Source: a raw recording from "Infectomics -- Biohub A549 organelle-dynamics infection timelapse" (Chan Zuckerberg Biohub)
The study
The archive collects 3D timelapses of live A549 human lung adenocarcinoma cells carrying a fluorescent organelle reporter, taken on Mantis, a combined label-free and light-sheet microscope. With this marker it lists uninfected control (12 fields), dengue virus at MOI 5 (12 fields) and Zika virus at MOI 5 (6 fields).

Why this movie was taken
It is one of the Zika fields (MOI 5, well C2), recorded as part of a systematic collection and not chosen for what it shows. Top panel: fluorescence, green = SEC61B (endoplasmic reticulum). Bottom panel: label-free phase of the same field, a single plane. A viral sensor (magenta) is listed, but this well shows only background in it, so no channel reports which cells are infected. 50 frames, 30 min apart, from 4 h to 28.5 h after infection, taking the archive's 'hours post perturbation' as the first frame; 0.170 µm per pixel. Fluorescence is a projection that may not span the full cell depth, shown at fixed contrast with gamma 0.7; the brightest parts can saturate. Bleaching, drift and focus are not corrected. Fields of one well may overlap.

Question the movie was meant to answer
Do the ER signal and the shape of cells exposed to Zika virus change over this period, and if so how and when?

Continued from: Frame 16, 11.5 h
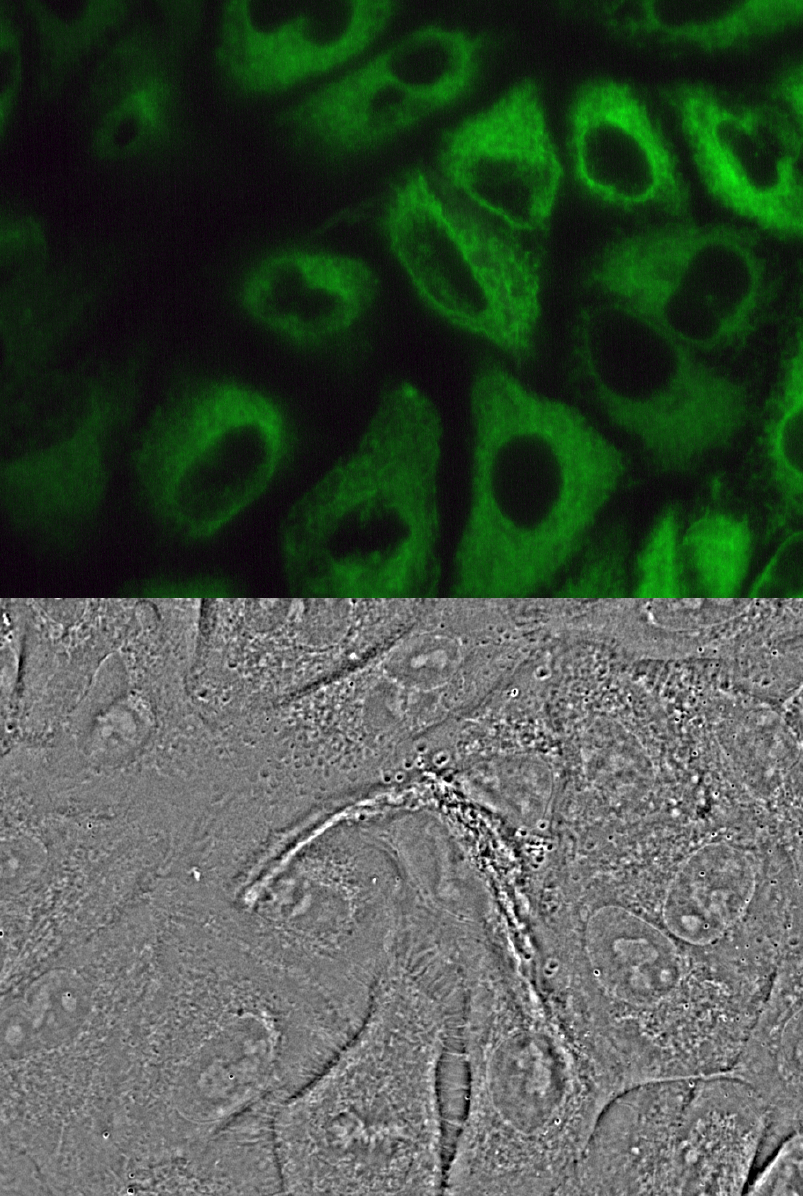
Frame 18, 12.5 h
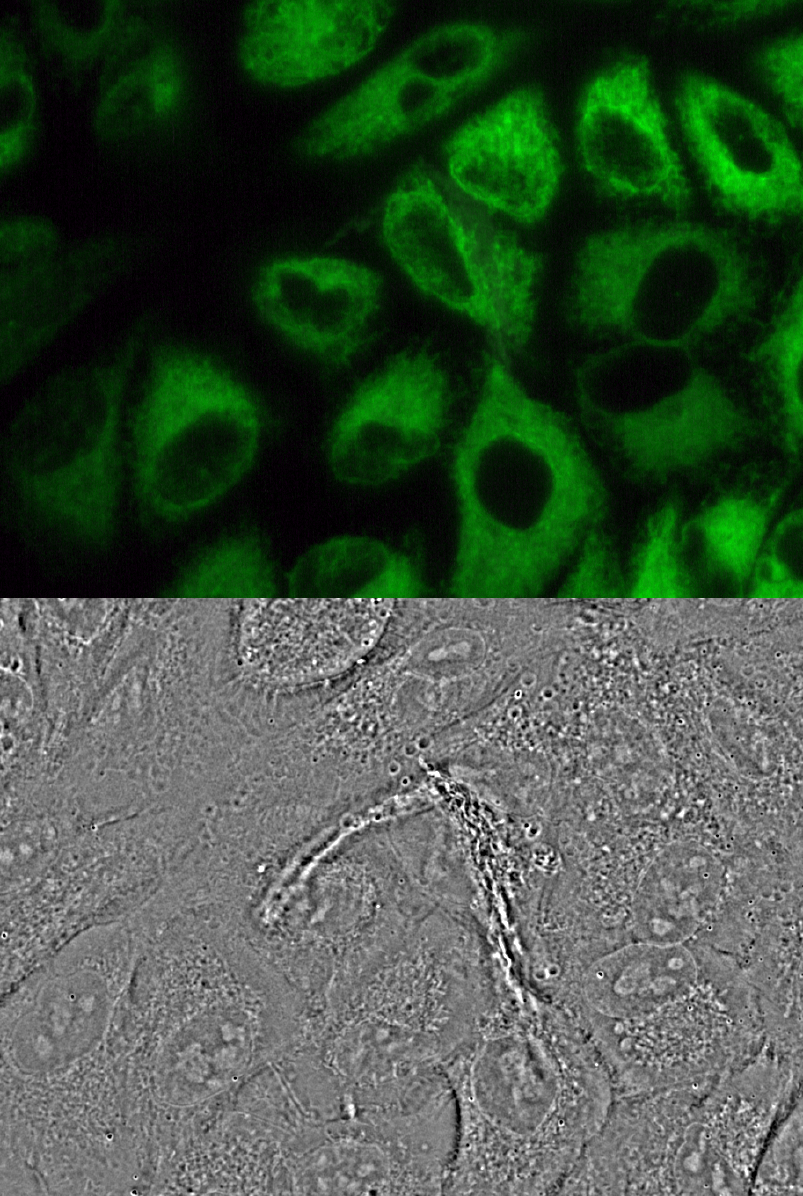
The fifth mitosis finishes, supporting the metaphase reading at 11.5 h. By 12.0 h the bottom-centre cell has become two daughters, and by 12.5 h they are rebuilding larger nuclei bounded by SEC61B-labelled ER. The upper daughter masses its ER on the side away from its sister, the same polarity seen after the third division. A compact phase-bright body with fine lines beside it lies between them, probably the midbody and intercellular bridge, so abscission may be unfinished. Re-spreading has closed much of the gap left by rounding.

The cell at the top probably enters mitosis next. It kept an indented, ER-bounded nucleus through 12.0 h, but by 12.5 h it has a sharp granular edge with short retraction fibres, and ER signal covers its nuclear gap.

In the touching pair at right, the upper nucleus becomes a smoother oval while the lower flattens against the shared border, perhaps through crowding. The lower cell's ER lies to one side, but this alone does not indicate Zika remodelling.

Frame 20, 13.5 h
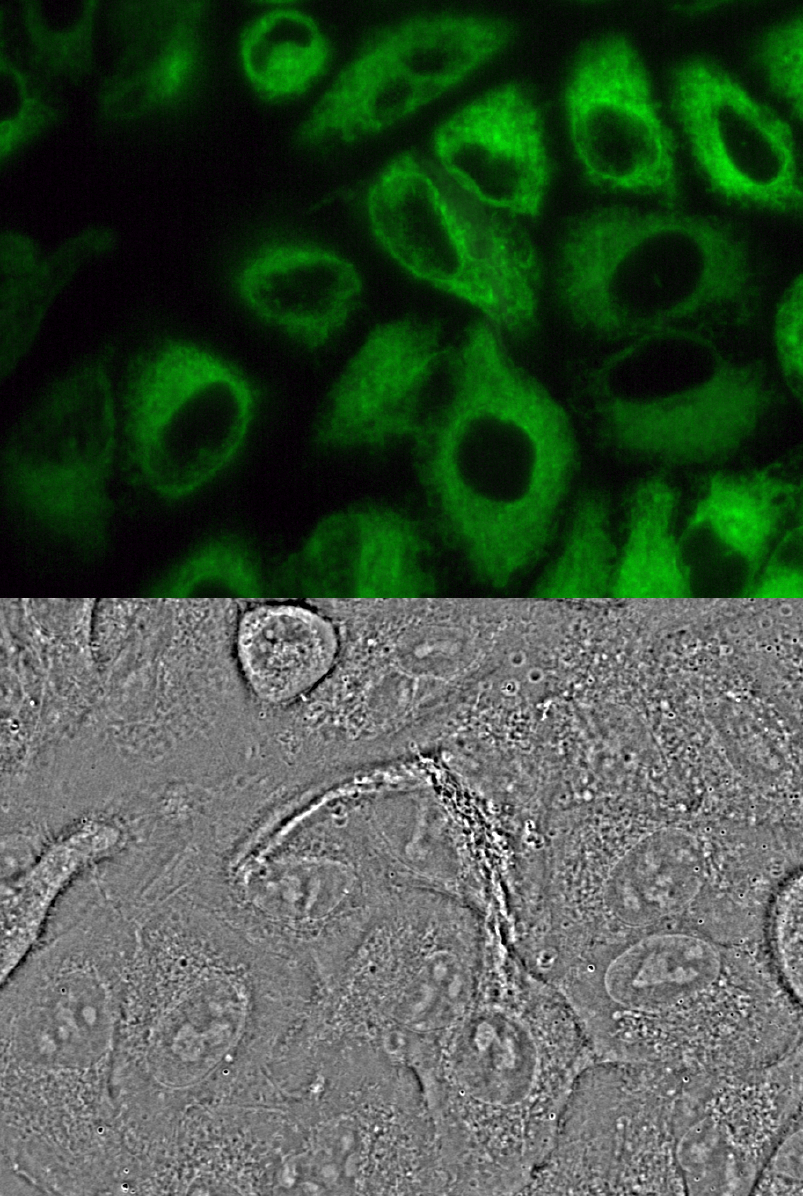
The top cell has probably divided, in line with its suspected mitotic entry. By 13.0 h its rounded body had shrunk, and by 13.5 h a compact cell about two-thirds as wide remains, its SEC61B-labelled ER forming a thick shell around an indented dark space, probably a re-forming nucleus. This may be one daughter, the other lying beyond the field. Neither a furrow nor a sister is seen, however, so leaving mitosis without dividing remains possible.

The upper daughter of the fifth division moves its nucleus from the side facing its sister to the flank beside the large neighbouring cell, leaving ER massed opposite. Its post-mitotic polarity is therefore temporary. The bridge-like lines are gone, leaving a small grain, so abscission has probably finished. The right daughter of the third division loses much of its nuclear indentation, though focus may contribute.

Two cells newly show sharp, thick edges: one at the right border is probably rounding for mitosis, while the dim left cell has pulled into a narrow shape, through retraction or early rounding. No distinct Zika remodelling is evident.

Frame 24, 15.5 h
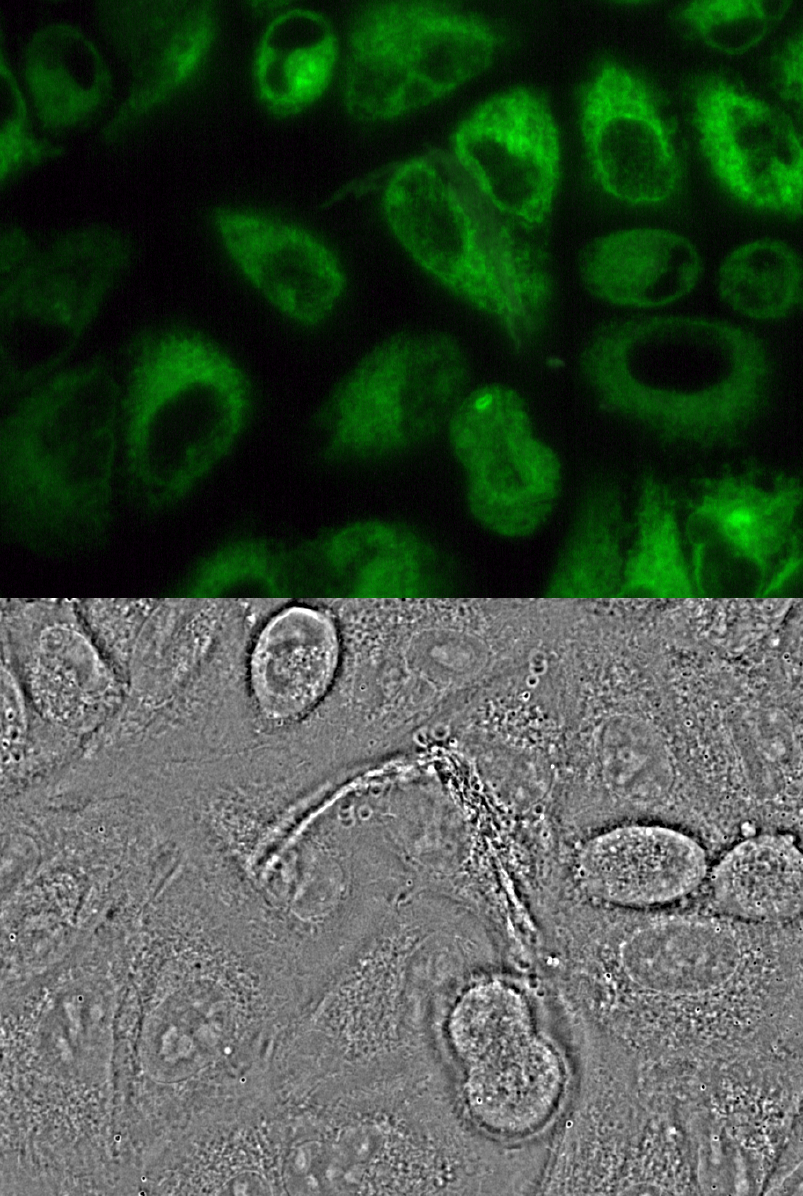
Mitosis continues at 15.5 h, while one interphase cell packs its ER into a compact patch. The upper cell of the touching pair kept an intact nucleus through 14.5 h. At 15.0 h its ER flanked a dark central band, matched by a bar in phase, which indicates a metaphase plate. By 15.5 h two compact daughters lie side by side. The large cell below the strand kept its nucleus through 15.0 h, then collapsed into a two-lobed body; mitosis is likely, though death remains possible. Two cells at the upper margin were round at 15.0 h and are flattening by 15.5 h, perhaps after divisions partly out of view.

At the lower right, a daughter of the fourth division concentrates its SEC61B-labelled ER beside a clear nucleus. A mass about 8 µm across at 13.5 h narrows to a bright patch of about 5 µm. In Zika-infected HeLa cells, ER gathers into perinuclear replication compartments from about 16 h [PMC10754076], so the timing is compatible. Ordinary ER stacking around the cell centre could explain a single cell equally well.

The dim left cell rounded by 14.0 h and re-spread by 15.0 h, so its retraction was temporary. The presumed top daughter remains compact, from delay or stress; neither is specific to Zika.

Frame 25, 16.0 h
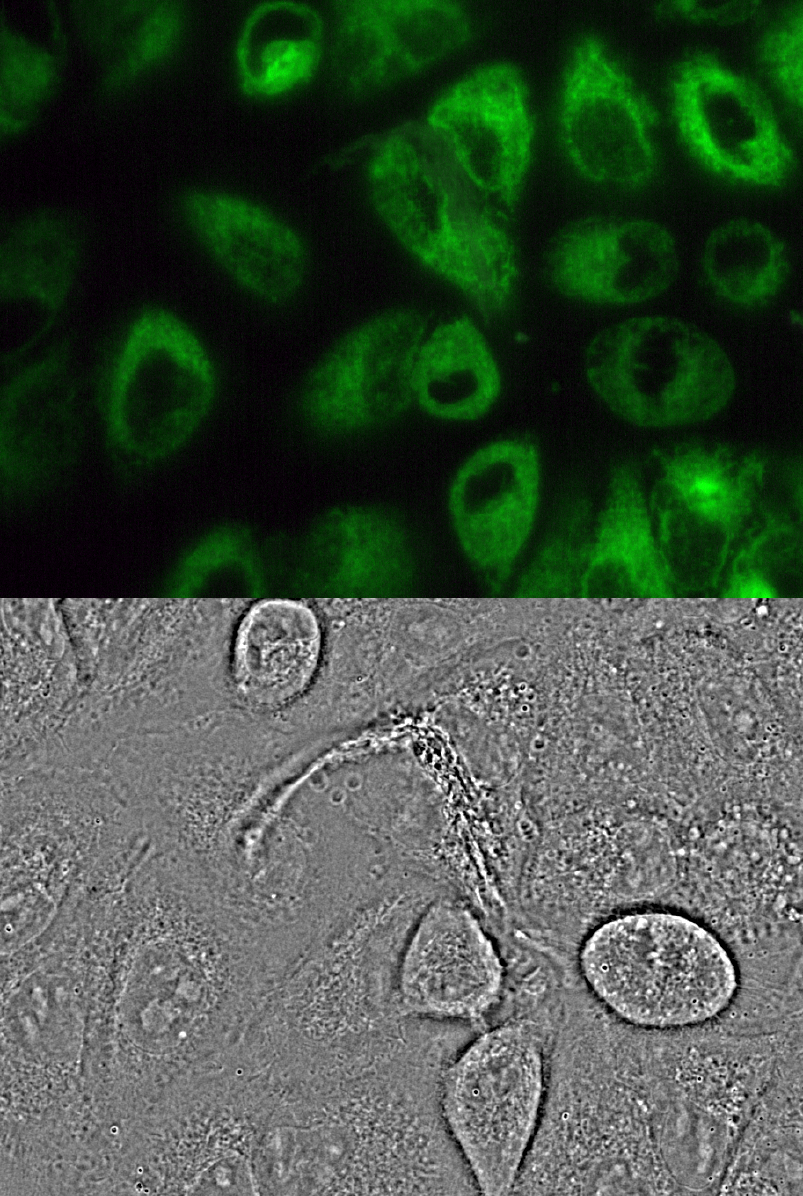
The two-lobed cell was dividing, so its waist at 15.5 h was a cleavage furrow rather than incomplete rounding or death. Two tapering daughters have drawn apart, and each has a clear dark space enclosed by SEC61B-labelled ER, probably a nucleus swelling inside its re-formed envelope. A narrow link between them in phase may be the intercellular bridge. The small bright ring is no longer seen, so that ER structure was transient or has left focus.

The lower cell of the former touching pair enters mitosis within this half hour. Its smooth oval nuclear gap has become a ragged band crossed by short ER strands, while its margin has rounded up with coarse central grains in phase. Envelope breakdown has probably occurred and chromosomes are congressing, in late prometaphase or metaphase.

The daughters above it have already flattened and enlarged their nuclei, whereas the presumed top daughter stays compact, with ER massed at one end. Division still explains the main ER changes; no distinct Zika remodelling is evident.

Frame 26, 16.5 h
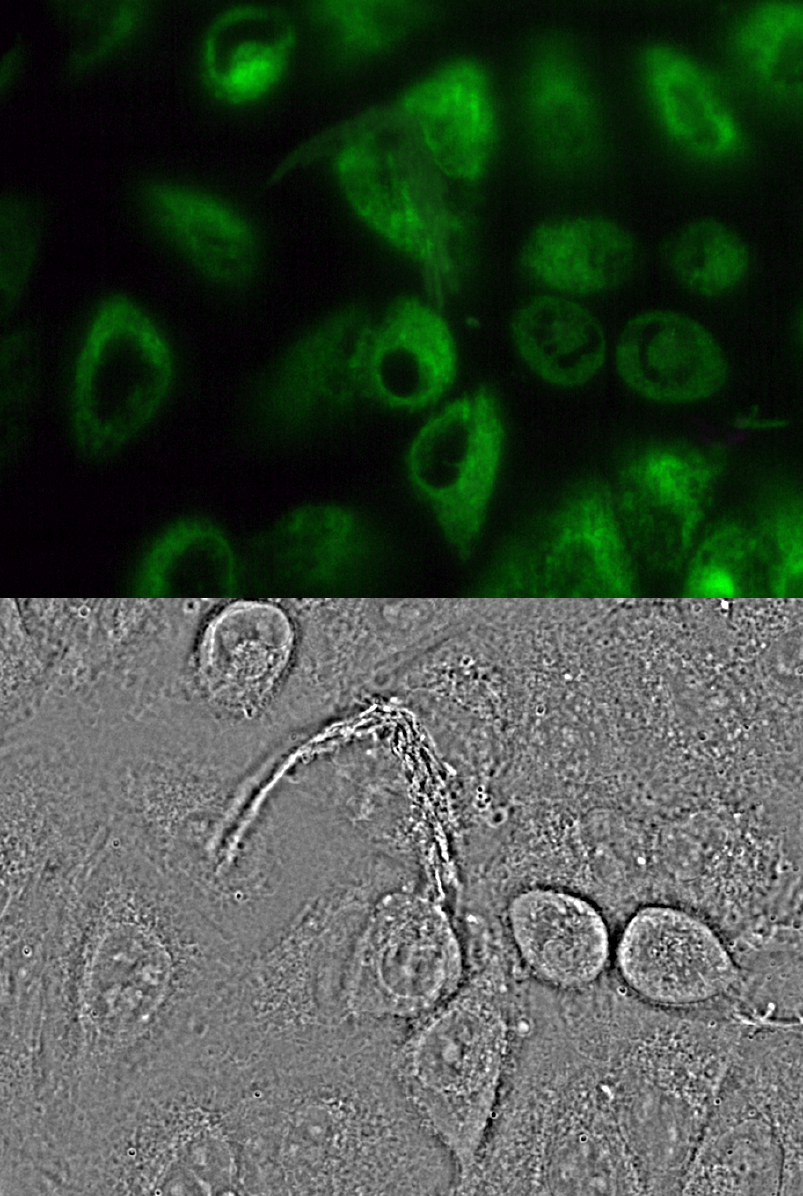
The lower cell of the former touching pair has divided, confirming that it was in late prometaphase or metaphase at 16.0 h. Two round daughters with sharp phase edges now lie on either side of a narrow cleft, so the furrow has closed completely or nearly so within 30 minutes. In each, a dark crescent on the sister-facing side curves around a central patch of SEC61B-labelled ER. This is probably a bowed telophase chromosome mass, with ER filling the hollow around the spindle pole. The other daughter's smaller dark spaces may be lobes of the same mass. These ER patterns could resemble vacuoles, but their timing fits mitotic exit.

The two-lobed cell's daughters are further along: their nuclear spaces have enlarged inside smooth ER rims, nucleolus-like bodies are visible, and both cells are flattening. The presumed top daughter remains compact. Several interphase cells blur together, probably from a focus shift, so no distinct Zika remodelling can be identified.

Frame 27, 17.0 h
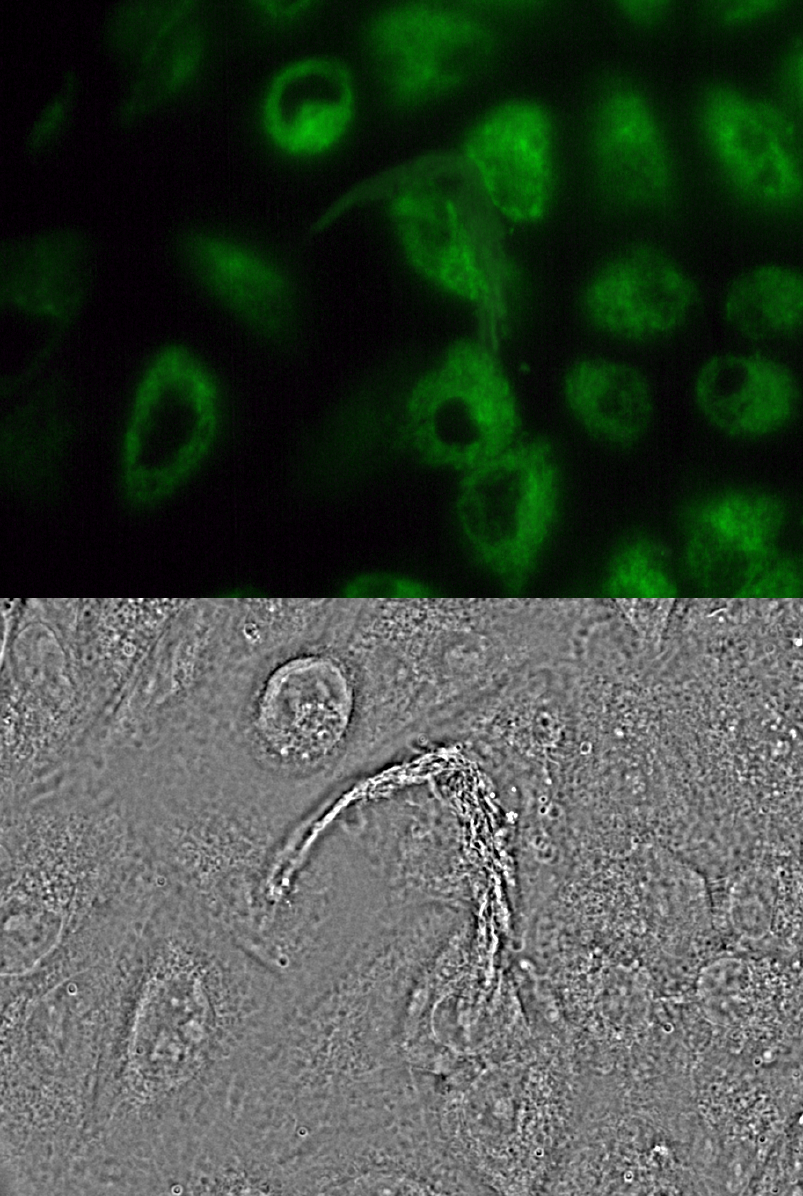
The newest daughters are leaving mitosis quickly, which supports reading their ER crescents at 16.5 h as telophase structure rather than vacuoles. Within 30 minutes both have lost their sharp, rounded phase edges and are re-spreading. In the right daughter, the crescent has given way to a rounded dark space on the sister-facing side, with SEC61B-labelled ER massed opposite. The left daughter roughly mirrors this, with a dimmer, less distinct space. These are probably nuclei swelling inside re-formed envelopes, in the same temporary polarity seen after earlier divisions. A fine phase line between them may be the intercellular bridge.

The two-lobed cell's daughters also keep flattening: the upper one's ER now frays into a network at its edge, and the lower one's phase outline fades. The presumed top daughter, by contrast, is still compact 3.5 h after it appeared, with ER massed at one end; delay or stress remain possible. The whole field has shifted, so cells gone from its edges were not lost. No distinct Zika remodelling is evident.

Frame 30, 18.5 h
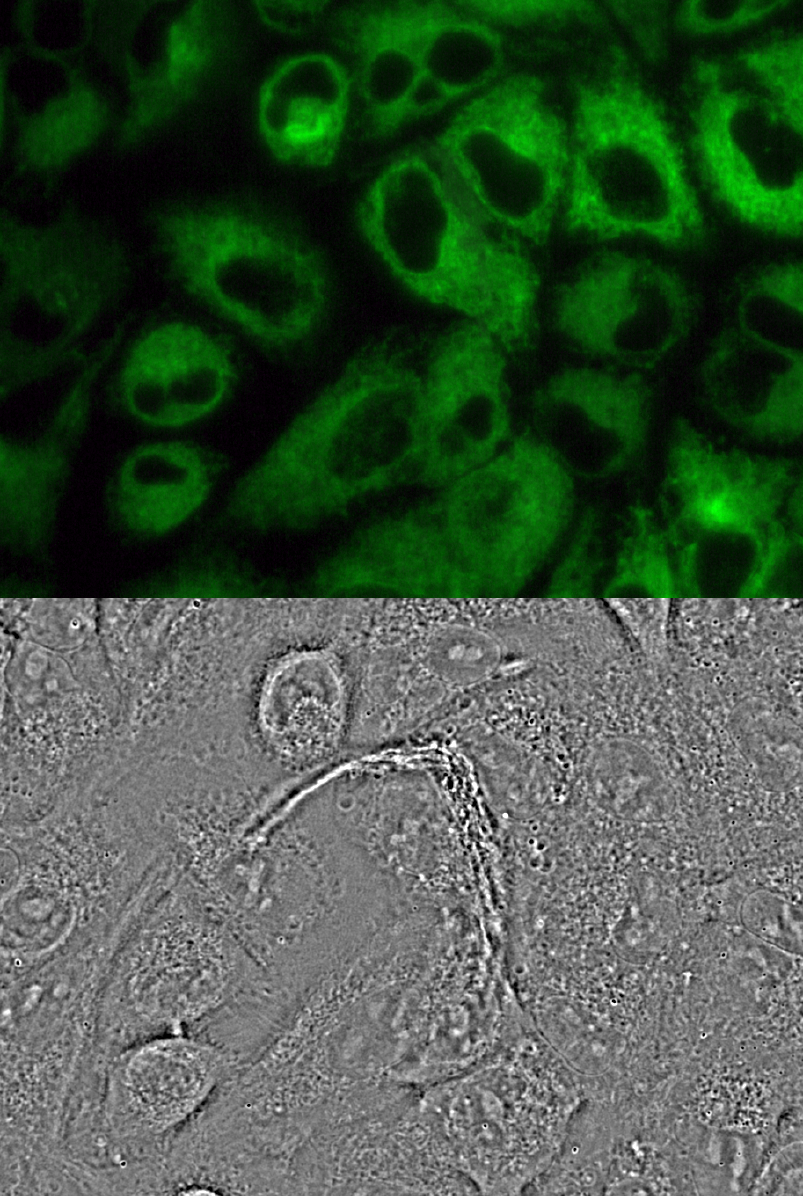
The lower-left cell, which had kept an interphase nucleus through 17.5 h, has divided. At 18.0 h it had rounded up with radiating retraction fibres, and coarse grains across its middle matched a ragged gap in the ER, probably condensed chromosomes. By 18.5 h the upper daughter is flattening around a two-lobed, ER-bounded nuclear space, while the lower stays rounder with a smaller one. A bright phase body between them is probably the midbody.

The lower-right cell keeps its compact SEC61B patch, 4 to 5 µm across, about 3.5 h after it formed. The patch dimmed at 17.0 h as focus shifted and was back by 17.5 h. Its persistence makes it a lasting candidate for Zika-like ER clustering, but ordinary ER stacking or local thickness could explain it in a single cell.

The presumed top daughter is still compact at 5 h, its bright ER mass denting the nucleus. The recent daughters at right also keep one-sided ER, so this polarity lasts hours. The field-wide brightening and sharper nuclei coincide with refocusing, so they do not show ER expansion.

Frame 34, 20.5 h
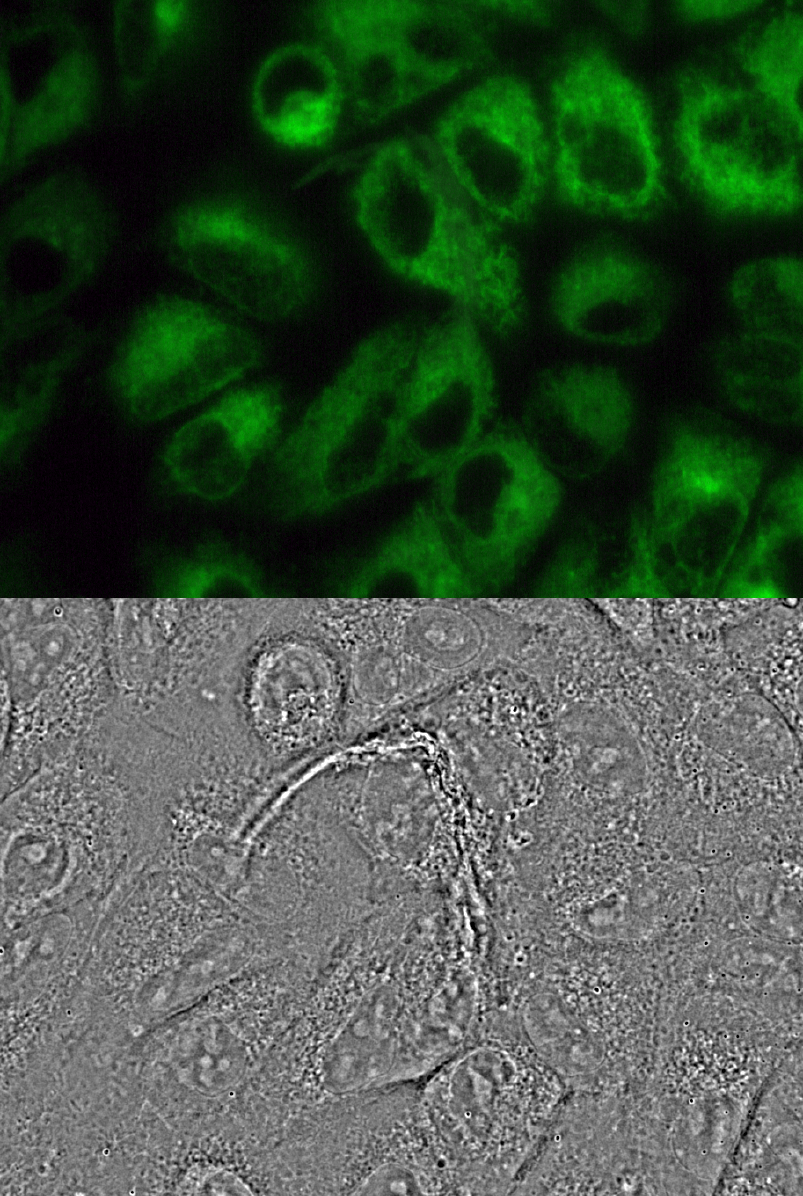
The lower-left sisters are re-entering interphase. By 19.0 h both have lost their rounded edges and the bright midbody body is no longer evident, though a sharp border still separates them, so abscission is unresolved. The upper daughter keeps its nucleus toward its sister, with SEC61B-labelled ER massed opposite. In the lower one, the nucleus moved from the sister-facing side to the flank within 30 minutes, probably as its cytoskeleton reorganised. No new mitosis is clear.

The bright ER patch in the lower-right cell persists at 20.5 h, now about 5.5 h old and still 4 to 5 µm across, so it has neither grown nor dispersed. Phase-dense granules, possibly lysosomes or lipid droplets, lie there too, so a thick juxtanuclear organelle cluster explains it as well as Zika remodelling. The cell beneath the strand's free end now has ER massed on one side, but its nuclear outline blurred at the same time. The presumed top daughter remains compact at 7 h.

Peripheral ER fades across the field at 20 h while phase still shows spread cells, favouring a higher focal plane over ER collapse. No shared Zika-like change is evident.

